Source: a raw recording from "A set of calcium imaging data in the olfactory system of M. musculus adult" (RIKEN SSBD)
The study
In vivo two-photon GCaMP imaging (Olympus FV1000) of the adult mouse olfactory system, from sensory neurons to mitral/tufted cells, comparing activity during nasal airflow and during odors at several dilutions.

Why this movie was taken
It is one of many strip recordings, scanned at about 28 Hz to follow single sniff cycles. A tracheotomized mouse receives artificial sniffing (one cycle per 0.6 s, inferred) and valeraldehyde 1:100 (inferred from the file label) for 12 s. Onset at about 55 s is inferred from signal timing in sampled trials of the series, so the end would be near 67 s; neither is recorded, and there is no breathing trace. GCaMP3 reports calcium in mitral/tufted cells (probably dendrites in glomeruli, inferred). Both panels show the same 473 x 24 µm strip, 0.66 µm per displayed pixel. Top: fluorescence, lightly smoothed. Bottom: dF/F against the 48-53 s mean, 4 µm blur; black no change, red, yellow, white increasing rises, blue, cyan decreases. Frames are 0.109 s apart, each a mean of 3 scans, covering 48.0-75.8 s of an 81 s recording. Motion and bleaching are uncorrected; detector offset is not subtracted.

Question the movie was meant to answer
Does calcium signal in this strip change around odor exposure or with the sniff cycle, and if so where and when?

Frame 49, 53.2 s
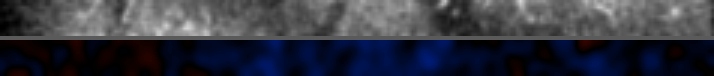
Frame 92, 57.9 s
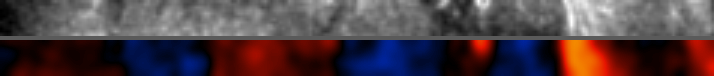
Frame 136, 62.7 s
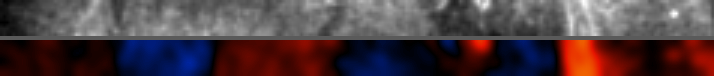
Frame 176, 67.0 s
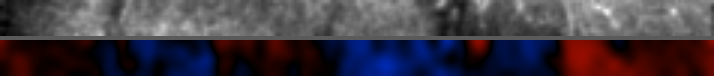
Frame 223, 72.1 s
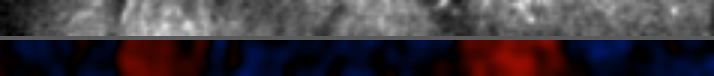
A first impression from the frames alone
Two kinds of suppression in one strip: one lowers the level and keeps the airflow rhythm, the other lowers the level and loses the rhythm. During odor the central glomerulus averages below its pre-odor mean but alternates between strongly negative frames (59.1, 61.5, 63.9, 64.6 s) and near-zero ones (58.3, 60.7, 63.0, 65.4 s); the measured swing stays near 15-19 percentage points. The second glomerulus and the neuropil before the bundle stay continuously negative, and the notes measure less than half of their earlier swing. Established circuit models allow subtractive effects (tonic hyperpolarization, loss of tonic input) and divisive ones (presynaptic block of axon release, shunting). Seeing both within a few hundred micrometres suggests glomerulus-specific inhibition, or that the central airflow drive is too strong to be gated. Slow bleaching could explain part of the central level shift, because that level does not recover after odor.

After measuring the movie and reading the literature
Odor weakens airflow rhythm unequally between neighboring glomeruli
In four of four recordings of one strip of mouse olfactory bulb, an odor cut the airflow-driven calcium rhythm of two regions to about a third and lowered their level, while a strongly driven glomerulus between them lost only about a fifth of its rhythm in three of four and showed no consistent level change, which points to different strengths of suppression and gives no support for two kinds.

What could not be tested comes first: no no-odor trial, other dilution or receptor-axon movie was available, and all four trials share one field, odor and dose.

Air moving through the nose drives a calcium rhythm of about 1.67 Hz in much of this strip. The question was whether valeraldehyde suppresses it in two ways: lowering the level while sparing the rhythm in a central glomerulus, and lowering both in a second glomerulus and in neuropil beside the excited bundle.

The second pattern is real in 4 of 4 trials. The rhythm falls to about a third of its reference (means 0.34 and 0.38), the level drops by 10-21% of baseline, and both return at odor end with a level overshoot. These changes exceed splits of no-odor periods for gain, and their abrupt reversal excludes bleaching.

The first pattern is not there as described. The central rhythm is reduced to 0.78-0.81 in 3 of 4 trials, outside the no-odor range of 0.93-1.13, and is 0.97 in the fourth. A pure offset would leave it unchanged. The central level does fall against the pre-odor period in 3 of 4 trials, as the first reader saw, but it stays low after the odor; against an interpolated reference the mean change is -0.030 +/- 0.026, and in trial 20 it rises. Onset steps beyond the no-odor range (-0.042, -0.055) in two trials leave room for a small true drop.

A simpler account is one suppression of graded strength, since smaller transients also lower the time average. Its predicted ratio of level loss to amplitude loss fits the second glomerulus and neuropil, but the centre loses less level than predicted. Subtraction with rectification predicts a still larger central level loss. For the second glomerulus a calcium floor remains possible, and indicator nonlinearity is open everywhere.

Averaging three scans lowers the rhythm by about 5% in all periods alike and cannot produce the difference. Light from the excited neighbour does not create the central gain loss, but it can produce the small central phase lag, so I do not keep that lag as a finding.

The cause is unmeasured. The nearest paper opened, PMC8059884, found suppressed mitral/tufted calcium usually accompanied by reduced glutamate input; interglomerular division is another candidate (PMC11908152). Heterogeneous suppression is known. What is left is a gain comparison between two glomeruli and one neuropil region, and the likely source paper, which I could not read, may contain it.

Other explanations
1. Two mechanisms, subtractive centrally and divisive in G2 and np: about 10%. For: central level falls against pre in 3 of 4, and gains differ more than twofold. Against: the central amplitude also falls in those same 3, which a pure offset would not do.
2. One subtraction with a calcium floor: about 15%. For: odor crests in G2 lie below pre-odor troughs in 3 of 4. Against: central level loss is smaller than any simulated rectified subtraction (4.4 or more per unit amplitude at matched gain 0.8). Resting calcium is unknown.
3. Bleaching or drift only: excluded for G2 and np by abrupt, reversible steps; can explain much of the central level, not its gain steps (onset 0.83, 0.91, 0.81, 0.70; offset 1.25, 1.00, 1.12, 1.21).
4. Display or detector floor: unlikely. G2 sits near 0.4 of display range, and amplitude ratios do not depend on a constant offset.
5. Contamination from the excited neighbour: removing it lowers the central gain slightly (0.81 to 0.74 in main), so it does not create the gain loss; it can account for most or all of the central phase lag.
6. Nonlinear GCaMP3, able to turn a subtraction into an apparent gain loss: not excluded.
7. Averaging: the 3-scan mean lowers 1.67 Hz amplitude by about 5% in every epoch alike, so it cannot create a difference between epochs.

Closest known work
Nearest: PMC8059884 (opened, passages read). Same: suppressive mitral/tufted calcium with odor, nearly always with suppressed glutamate input. Differs: the passages do not separate gain from offset of an airflow rhythm. Left as new: only the per-glomerulus gain figures, in one field.
PMC11908152 (opened): suppressed mitral/tufted glomeruli alongside excited ones, interglomerular division model; awake, concentration series, no per-sniff gain in the passages.
PMC6597857 (opened): artificial inhalation, two-photon, suppression with odor or clean air; single cells, 0.25 Hz, suppression rare.
PMC6367436 (opened): lateral inhibition differs between neighbours and with respiration phase; spikes with optogenetic spots.
PMC13116878 (opened): airflow-dependent basal glomerular activity; not odor-evoked gain.
PMC7378796 (opened): sniff-locking and inhibitory odor responses; no glomerular gain/offset contrast in the passages.
PMC3027679 (opened): airflow drives respiration patterns in rat bulb units.
PMC3610170 (opened): global subtraction discussed; no per-glomerulus rhythm gain in the passages.

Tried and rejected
Central offset with preserved amplitude: rejected in 3 of 4 trials; in trial 20 amplitude is kept but the level rises. Central phase lag (7-12 deg against pre in 4 of 4, 3-11 deg against post, two trials within about one SE): withdrawn as a finding, since removing 20-30% neighbour signal abolishes or reverses it in 2 trials and shrinks it in the others, and no-odor phase drift is up to 5 deg. Motion as source of the rhythm: mean shift about 1.5 px in main; fitted 1.67 Hz displacement at most 0.5 px at the two left windows, up to 1.35 px at the responding right window in trial 20, where brightness change biases the fit. Display colour: the bottom panel gives the same ordering. One script failed on formatting, rerun as a check.

